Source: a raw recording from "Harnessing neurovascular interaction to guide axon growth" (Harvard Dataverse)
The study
The authors grow small vessels from human brain endothelial cells (hCMEC/D3, unlabelled) and GFP-labelled human brain pericytes in a collagen/hyaluronan gel inside a microfluidic device, for use in spinal cord repair. This assay tests the vessel barrier; no neurons or axons are described in it.

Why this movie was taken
It is one of several stage positions in one device, in a set recorded with or without thrombin. This gel is read from the file name as grown without flow; no thrombin is named. Day 5 is taken from the paper. 4-kDa FITC-dextran is perfused through the gel, outside the vessels; pump rate and perfusion onset are unrecorded. Live, single confocal plane. Grey is 488 nm fluorescence: GFP (cells) and dextran (diffuse) share one channel, and endothelial cells carry no label. 72 frames, 60 s apart: frames 1-60 are 0-59.0 min, 61-72 are 65.4-76.4 min, with a pause between. 0.82 µm/pixel. Smoothed, shrunk, fixed contrast, gamma 0.7; not registered, so gel or focus drift can shift cells or take them out of the plane. The field may overlap others and need not contain a lumen.

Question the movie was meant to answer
How does dextran signal change over time in the gel and inside any vessel lumens in this plane?

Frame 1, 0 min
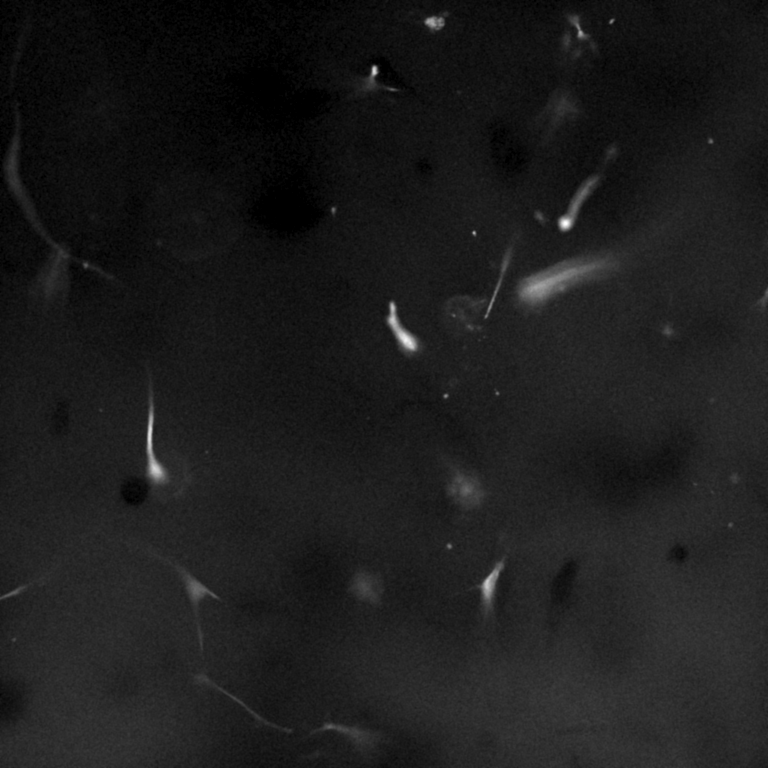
Human brain endothelial cells and pericytes share a collagen/hyaluronan gel here, and the assay asks how well the endothelium keeps a small tracer out. Where endothelial cells line a lumen, tight and adherens junctions should restrict passage between cells, and pericytes are known from other work to help stabilise that barrier. A 4-kDa dextran moves easily through hydrated matrix, so the gel should fill first; a sealed lumen would then lag behind it, and a leaky one would catch up. Thrombin loosens such junctions in other endothelia, but none is named here.

The GFP pericytes are sparse and mostly separate, with spindle-shaped or branched bodies and long thin processes, as expected of cells spread in a soft 3D matrix; blurred ones probably lie partly out of plane. The gel already carries a faint, uneven haze, weakest in one upper corner and stronger toward the opposite side, which suggests early dextran arrival, although background or uneven illumination could contribute.

Several darker regions interrupt the haze, including a sharp round one beside a pericyte's cell body and broader, diffuse ones. These could be unlabelled endothelial cells, single or clustered, excluding tracer, or lumens it has not entered. One frame cannot distinguish them, and no continuous vessel wall is evident.

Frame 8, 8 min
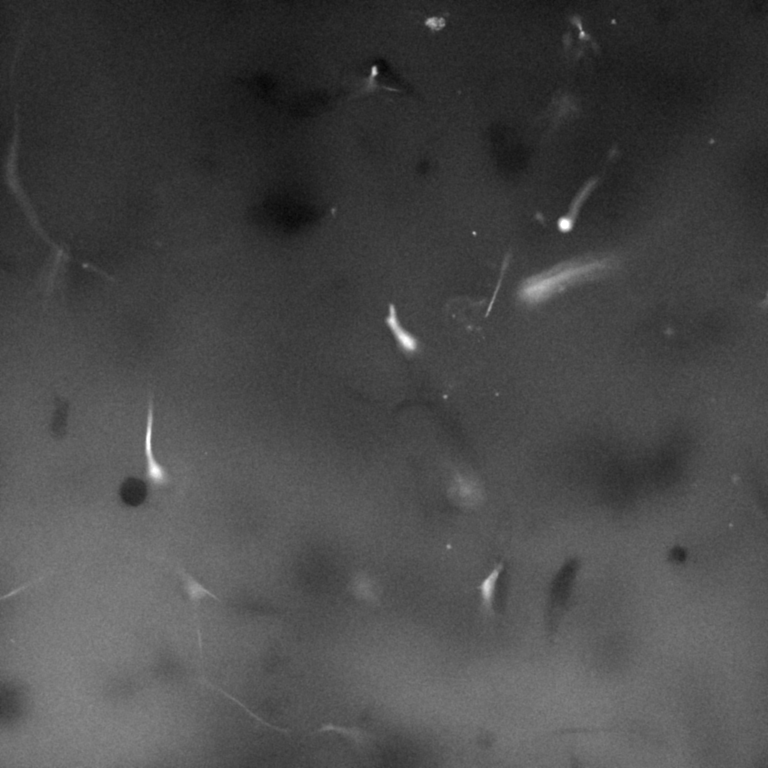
Dextran is spreading through the gel, supporting early tracer arrival as the source of the initial haze. The gel brightens first and most on the side that was already brighter, then across the rest of the field, and the gradient persists at 7 min. The rise there is steep over the first 4-5 min, then slows. A 4-kDa tracer can diffuse a few hundred micrometres in hydrated matrix in this time, so diffusion could account for much of the spread, though flow through the gel may help.

The filling matrix exposes what excludes tracer. The round body beside the pericyte stays sharply dark, and a spindle-shaped one and a faint curved strand stand out more clearly. Their compact or elongated shapes suggest unlabelled endothelial cells, although narrow, unfilled lumens remain possible. Broad dark patches lighten somewhat, which out-of-plane dextran could cause without any leak.

The pericytes largely hold position and shape; their thinner processes fade mainly because the surrounding dextran reduces their contrast.

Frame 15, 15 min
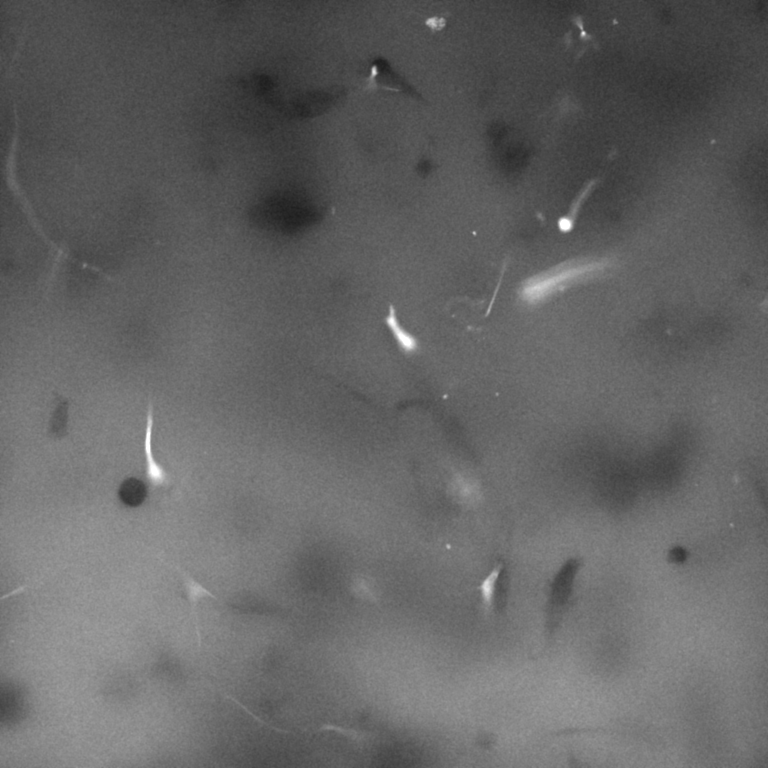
Dextran keeps moving down its gradient, and both sides of the gel load at a similar pace. The dim far half roughly doubles its signal between 7 and 14 min, while the side that filled first gains only about a third of its own level. The absolute difference between them barely changes, so the gel is evening out in proportion but the tracer still has a steep slope to run down. That fits diffusion through open hydrated matrix, though slow flow could add to it.

The excluded spaces do not catch up. The round body beside the pericyte and the spindle-shaped one stay dark, while a crescent-shaped body and the tapered dark one touching a pericyte in the late-filling region sharpen as tracer surrounds them. The curved strand also shows more of its length, so it was probably present all along and has not grown. Intact membranes of unlabelled, probably endothelial, cells would explain this; a sealed lumen would too, but no wall enclosing one is resolved. Slight lightening within the blurred patches may be out-of-plane dextran.

Some pericytes lie directly against dark bodies, possibly pericyte-endothelial contacts. The pericyte bodies do not migrate, and any loss at their process tips is only a few micrometres.

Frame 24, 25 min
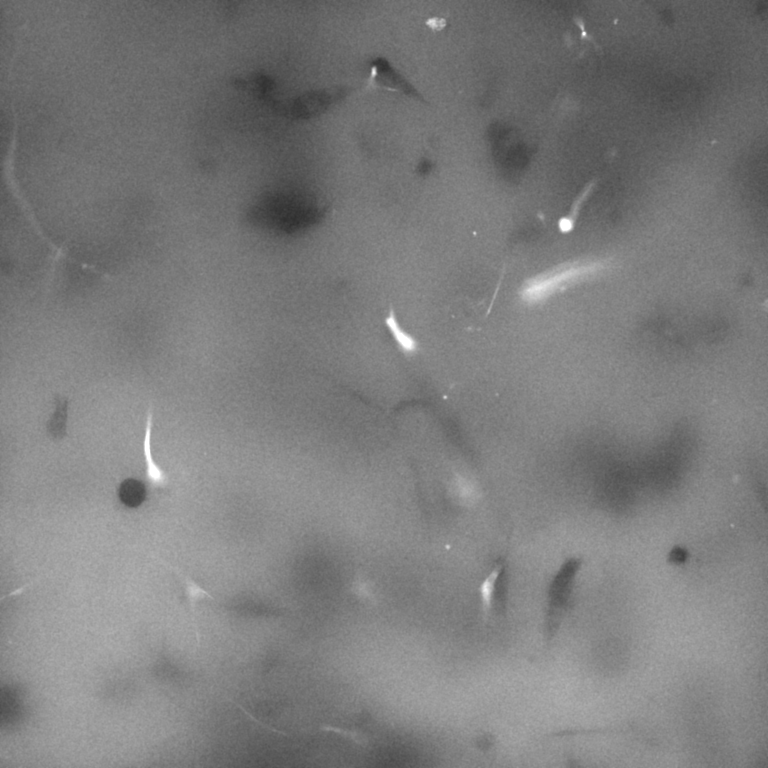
The gel is still loading on both sides, but its tracer distribution is now truly evening out. The late-filling half gains more than half of its 14-min level by 23 min, while the side that filled first gains about a sixth, so the difference between them shrinks. This fits diffusion weakening as its gradient flattens, with the first side nearing the supplied concentration sooner.

After 23 min of recorded exposure, the round body beside the pericyte, the spindle and the tapered body at the pericyte contact remain dark against the brighter matrix. This persistent exclusion favours intact cells, though a sealed lumen is still possible. The crescent and a nearby mass in the late-filling half show lobes and a mottled interior. Tracer outlining clustered cells could produce this, as could a slow focus change, so it is not evidence of leak. The small dark body near one edge keeps its forked tip and its exclusion.

The pericyte bodies stay in place and their faintest processes lose further contrast against the dextran. The central pericyte's short upper process and the process beside the round body each end a few micrometres closer to the cell, which could be slight retraction or tips leaving the plane.

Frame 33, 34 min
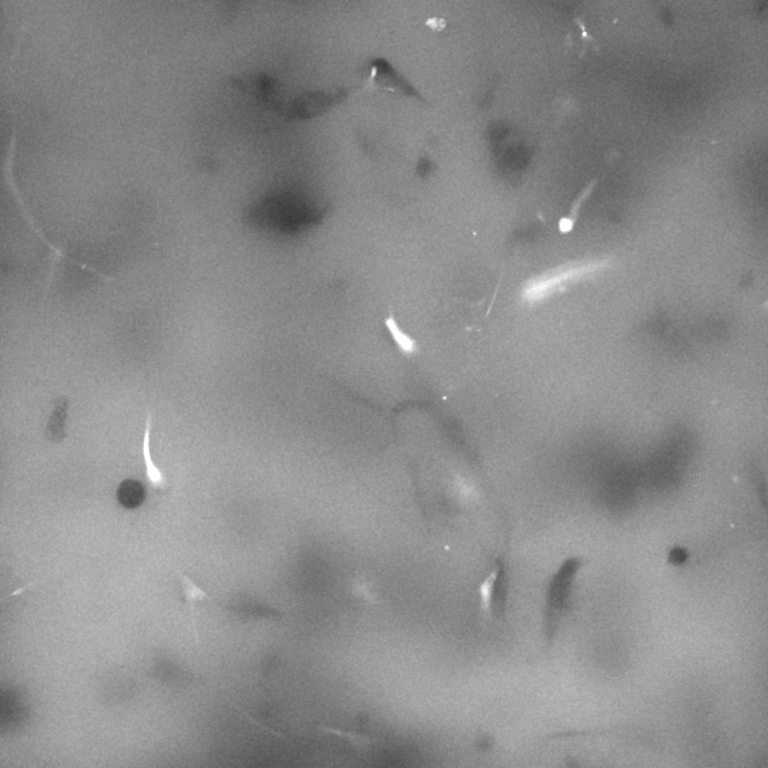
The gel is approaching a more even tracer load but has not finished filling. Between 23 and 32 min the late-filling half gains about a quarter and the side that filled first a little under a tenth, so the gradient is shallower, as expected when diffusion runs down a weakening concentration difference.

The brighter matrix now outlines the curved strand as an arch, with one faint limb running toward the tapered dark body at the lower pericyte contact. It is probably a thin, unlabelled endothelial cell or chain of cells excluding dextran. It could instead be part of a vessel wall, but the space it partly encloses is about as bright as the gel outside and the outline is not closed, so it shows neither a sealed lumen nor a leak.

The round body, the spindle and the small forked body near one edge keep the same darkness relative to the gel, which still favours intact cells and gives no sign of tracer entry. The pericyte bodies hold their positions apart from a slight shift shared with the round body, probably gel drift. The central pericyte's upper process and the one beside the round body continue to shorten by a few micrometres.

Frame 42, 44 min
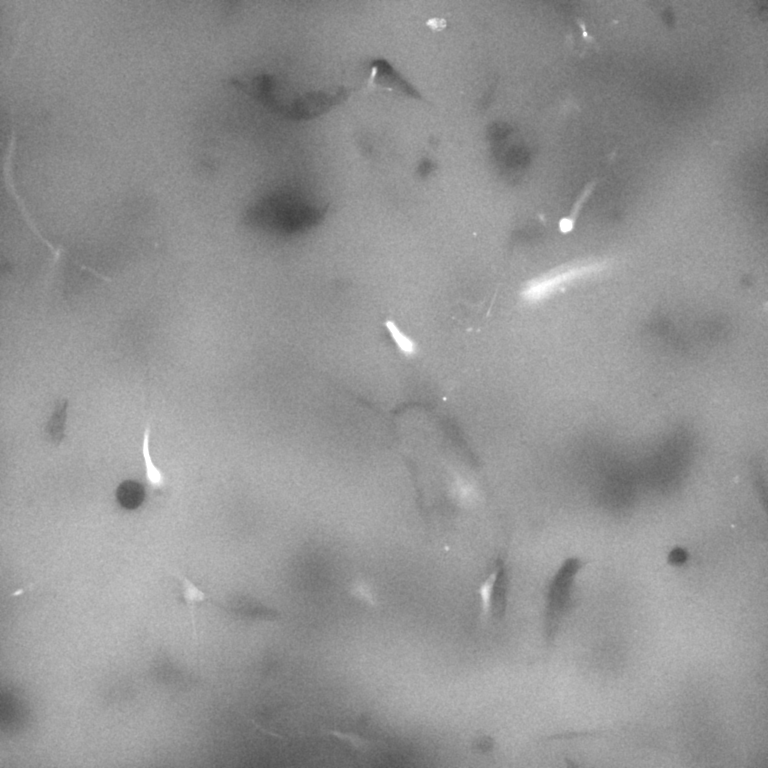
The gel is still loading slowly. From 32 to 41 min the late-filling half gains about an eighth and the side that filled first only about 4%, so the residual gradient continues to drive tracer into the far side. Uneven illumination or out-of-plane cells could also contribute to the remaining difference.

The round body, spindle, crescent and the small forked body near one edge hold a constant darkness relative to the rising dextran outside, which again favours intact, probably endothelial, cells excluding it. The lower inner limb of the arched strand is slightly crisper, but its outline is still open and the enclosed space matches the gel, so no sealed lumen is shown.

Several pericytes keep their cell bodies in place while their processes visibly shorten. The central pericyte's upper process has lost roughly 12 µm since the start, and the process beside the round body has receded steadily while a faint dark thread now lies along its former path. Either the processes are retracting, or oblique processes are leaving a slowly drifting plane; the thread suggests that some GFP-poor process may remain and exclude dextran.

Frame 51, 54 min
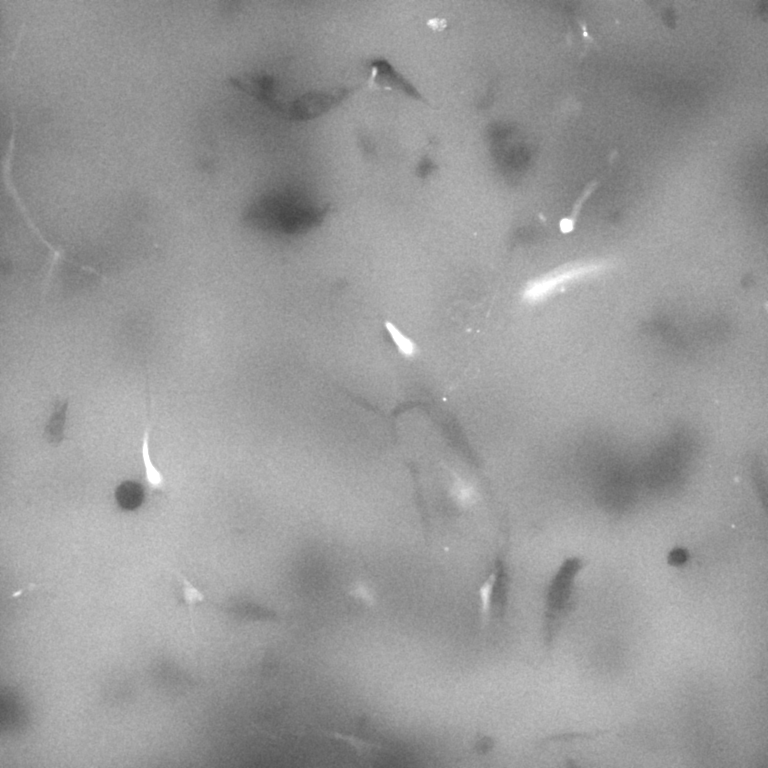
The gel is nearing its tracer plateau but has not reached it. By 50 min the late-filling half has gained a further 8% or so in 9 min and the side that filled first about 3%, so a small net inflow of dextran persists.

Exclusion still holds: the round bodies, spindle and tapered bodies stay dark, as expected of intact, probably endothelial, cells. The crescent keeps its oval, paler-centred lobe joined to a second lobe, more like adjoining cells than one lumen. Its paler centre could be dextran above or below a thin cell, so it does not show leak.

The arched strand's outer limb is now traceable almost to the tapered body at the pericyte contact, and its lower inner limb is also slightly darker. Blurred pericytes elsewhere sharpen gradually over the same period, so a slow, one-way focus drift explains this better than growth. The enclosed space still matches the gel. Fine pericyte processes keep fading without recovery: the small branched pericyte's lower process is barely visible, and the tip beside the round body has receded further. Focus drift could contribute to that too, so retraction is possible but unproven.

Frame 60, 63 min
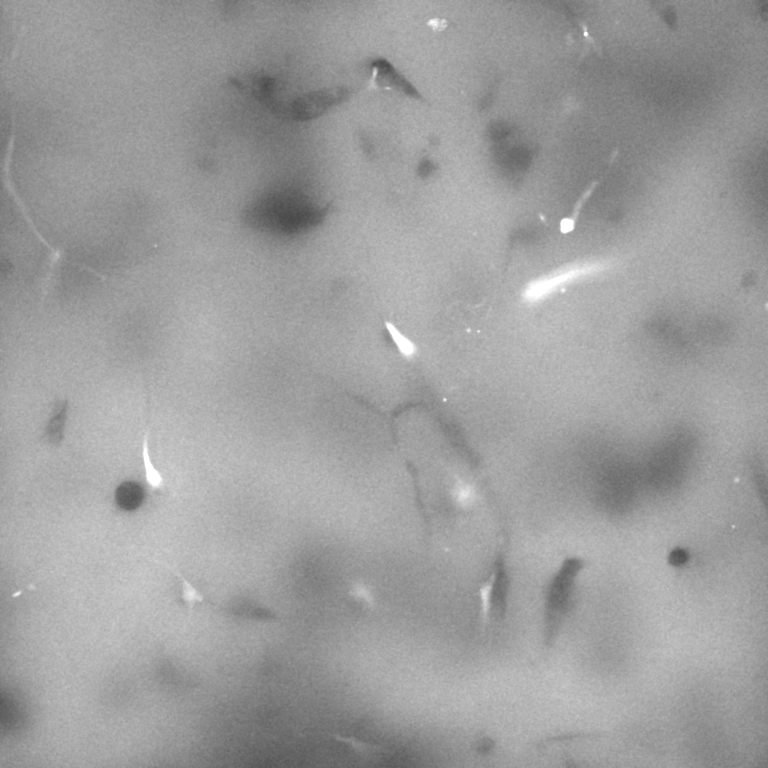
The gel continues to fill very slowly. At 59 min the late-filling half is about 6% above its level 9 min earlier and the side that filled first only about 2%, so supply slightly exceeds loss on the far side while the near side is close to steady.

The round and tapered bodies still exclude dextran, consistent with intact, probably endothelial, cells. The arched strand's lower inner limb has sharpened a little and the outer limb is almost continuous, but the outline remains open and the enclosed space matches the gel, so there is still no lumen whose barrier could be judged.

A thin dark thread more clearly links a small branched pericyte to the neighbouring dark spindle, and a dark edge shows beside the central pericyte. These may be pericyte-endothelial contacts, though overlap in depth could look the same. The thread also runs where the branched pericyte had a GFP-bright arm earlier, so it could be that arm, now dimmer than the dextran it displaces. That pericyte's lower process has all but disappeared, and the process beside the round body is still shortening.

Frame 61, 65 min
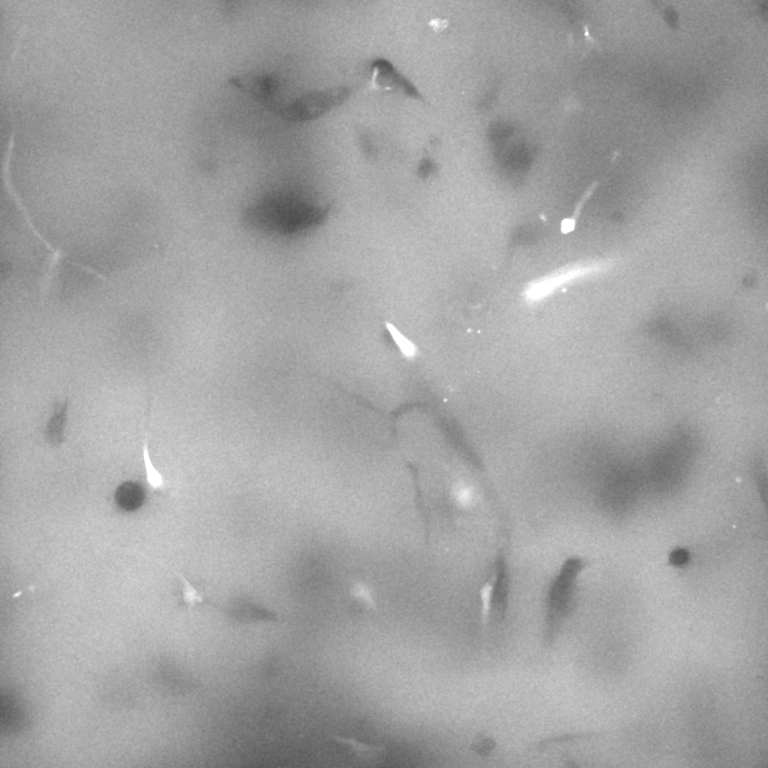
Across the 6.4-min pause the gel has gained tracer signal rather than holding still. At 65.4 min the late-filling half is about 7% brighter than at 59 min and the side that filled first about 3%, more than the preceding drift would give. Further dextran loading explains part of this; a change in perfusion or imaging at the restart could explain the rest, since neighbouring fields recorded on the same schedule step up as well.

The round and tapered bodies remain dark, still consistent with intact, probably endothelial, cells excluding tracer. The blurred, mottled mass in the late-filling half keeps its two-lobed form, more like a small cell cluster than a lumen, and no continuous wall is resolved.

The process of the pericyte beside the round body has shortened by a few more micrometres across the gap, in line with its earlier pace, and the dark thread persists beyond its tip. The arched strand's inner limb and side branch show no clear change, and its outline stays open. The large branched pericyte's main process is sharper than earlier in the recording, as a slow focus drift would produce.

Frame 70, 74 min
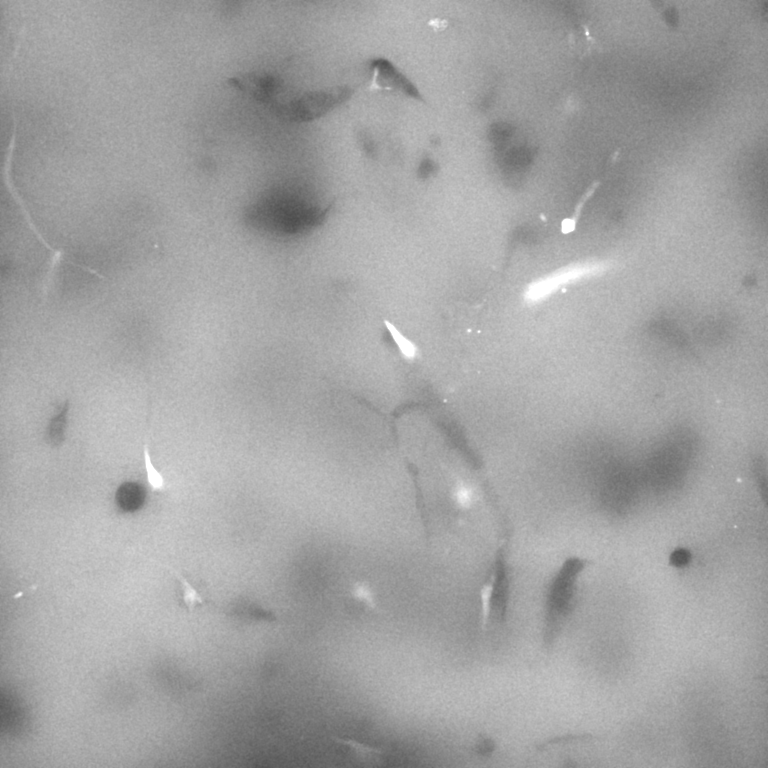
The gel is holding its tracer plateau 74 min into the recording. Matrix brightness changes by only about 1% over these 9 min and the shallow residual gradient remains, so dextran supply and loss are balanced or the gel is close to equilibrium.

The round, spindle and tapered bodies still exclude tracer, which after more than an hour of exposure fits intact, probably endothelial, cells. The mottled mass in the late-filling half still appears as two adjoining dark lobes, which favours a small cell cluster over a lumen.

The arched strand's inner limb keeps a faint gap between its upper stub and its lower segment. The outline does not close and the enclosed space matches the gel, so this field shows matrix filling but offers no clear lumen in which to judge the barrier.

The pericyte bodies keep their positions, but the process beside the round body loses a few more micrometres although the dextran around it is now steady. Rising haze therefore cannot explain this part of the loss, leaving slow retraction or an oblique process leaving the plane.

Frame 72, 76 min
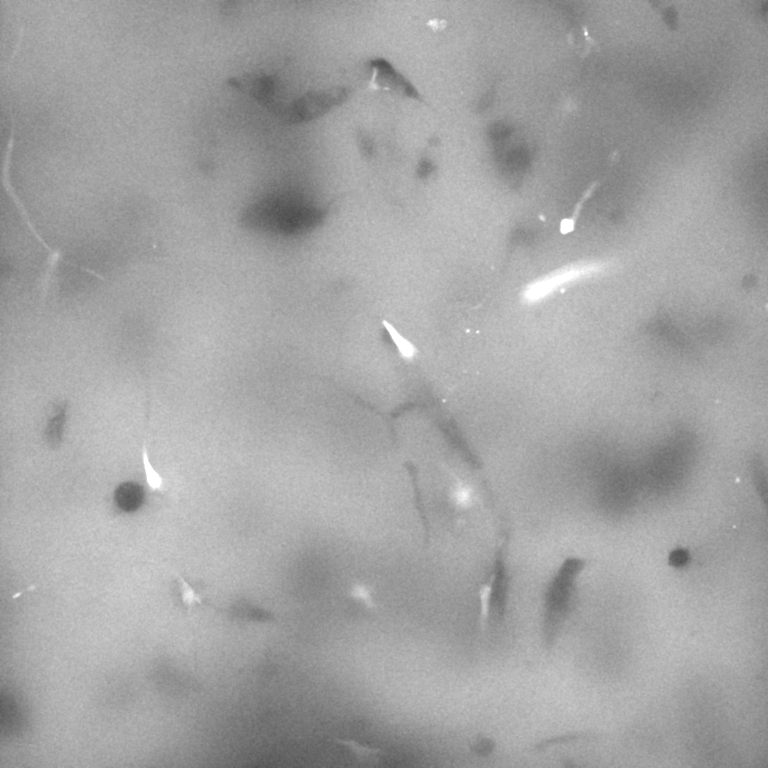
The gel ends the recording at its tracer plateau. Matrix brightness and the shallow residual gradient show no clear change over these last two minutes, so any remaining dextran supply and loss are still balanced, or the gel is near equilibrium.

The round, spindle and tapered bodies remain dark, as expected of intact, probably endothelial, cells. The arched strand keeps its bend, its open inner limb and its faint side branch without measurable change, so nothing here suggests growth or regression. Pericytes and dark bodies shift together by about 1 µm, which is gel drift and not migration.

Across the movie, dextran filled the matrix while these bodies excluded it, and several pericytes lost visible process length while their bodies stayed in place. No lumen enclosed by a resolved wall appeared, so the field cannot show whether the endothelial barrier was tight or leaky.

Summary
Human brain endothelial cells (unlabelled) and GFP pericytes share a hydrated gel, which a 4-kDa dextran crosses readily while intact membranes should keep it out. Times here are recording times, up to 4 min earlier than the labels before the pause. At 0 min the matrix was only faintly loaded. It filled steeply over the first 4-5 min, beginning on the initially brighter side. Both sides then rose at a similar pace until about 14 min, after which the far half caught up and the gradient flattened, as expected of diffusion, possibly helped by flow. The far half was still gaining about 6% per 9 min at 59 min, stepped up about 7% across the pause, and was flat within about 1% only from 65 to 76 min, with shallow unevenness left.

Round, spindle and tapered bodies stayed dark throughout; most are probably endothelial cells. Their darkness relative to the gel was nearly constant from about 23 min, so no tracer entry is seen. An arched strand was already faintly outlined by 7 min, and by 59-65 min its outer limb could be followed almost to a tapered body beside a pericyte, probably as filling and a slow one-way focus drift revealed more of it. Pericyte bodies kept their positions apart from drift, although several visible processes shortened or faded.

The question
Partly. The gel half is clear: dextran rises quickly, spreads toward the late-filling side, slows and levels off (compare 0, 23, 41 and 59 min, then 65 and 76 min). The level is relative, because brightness is not calibrated to concentration. The step across the pause also appears in two neighbouring fields, so continued filling, a perfusion change and an imaging change cannot be separated, and the final plateau need not be true equilibrium.

The lumen half is not answered. No continuous wall encloses a space in any frame. The area beneath the arched strand is open and matches the surrounding gel, so it reveals neither leak nor barrier. Dark bodies at 65 and 76 min show persistent exclusion, but intact cells explain this as well as a sealed lumen would. Barrier function, and any thrombin effect, cannot be judged here.

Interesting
1. The pericyte beside the round body loses about 30 µm of visible process from 0 to 76 min, at a fairly steady 0.4 µm/min, and still loses some after dextran levels off, so haze alone cannot explain it. A faint dark thread lies along its former path from about 41 min. Real withdrawal, or an oblique process leaving the slowly drifting plane, would both fit; the thread suggests a GFP-poor process remains and excludes dextran. High confidence in the loss, low in retraction; a far-red membrane dye and z-stacks would test it.

2. Dark tapered bodies lie against the upper and lower pericytes, and a thread joins another pericyte to a spindle. These could be early pericyte-endothelial contacts, but the thread follows a formerly GFP-bright arm, and in a neighbouring field a faint GFP cell turned dark as dextran rose. Dim pericyte parts are therefore a serious alternative for features that darken late, though not for bodies dark from the start. Low to moderate confidence in contacts; CD31 with N-cadherin staining in 3D would separate these.

3. The arched strand could be an endothelial cord that has not yet formed a lumen, which static culture might favour. Low confidence, since one plane can miss a lumen. Z-stacks with VE-cadherin and podocalyxin staining, compared with flow-grown gels, would test it.

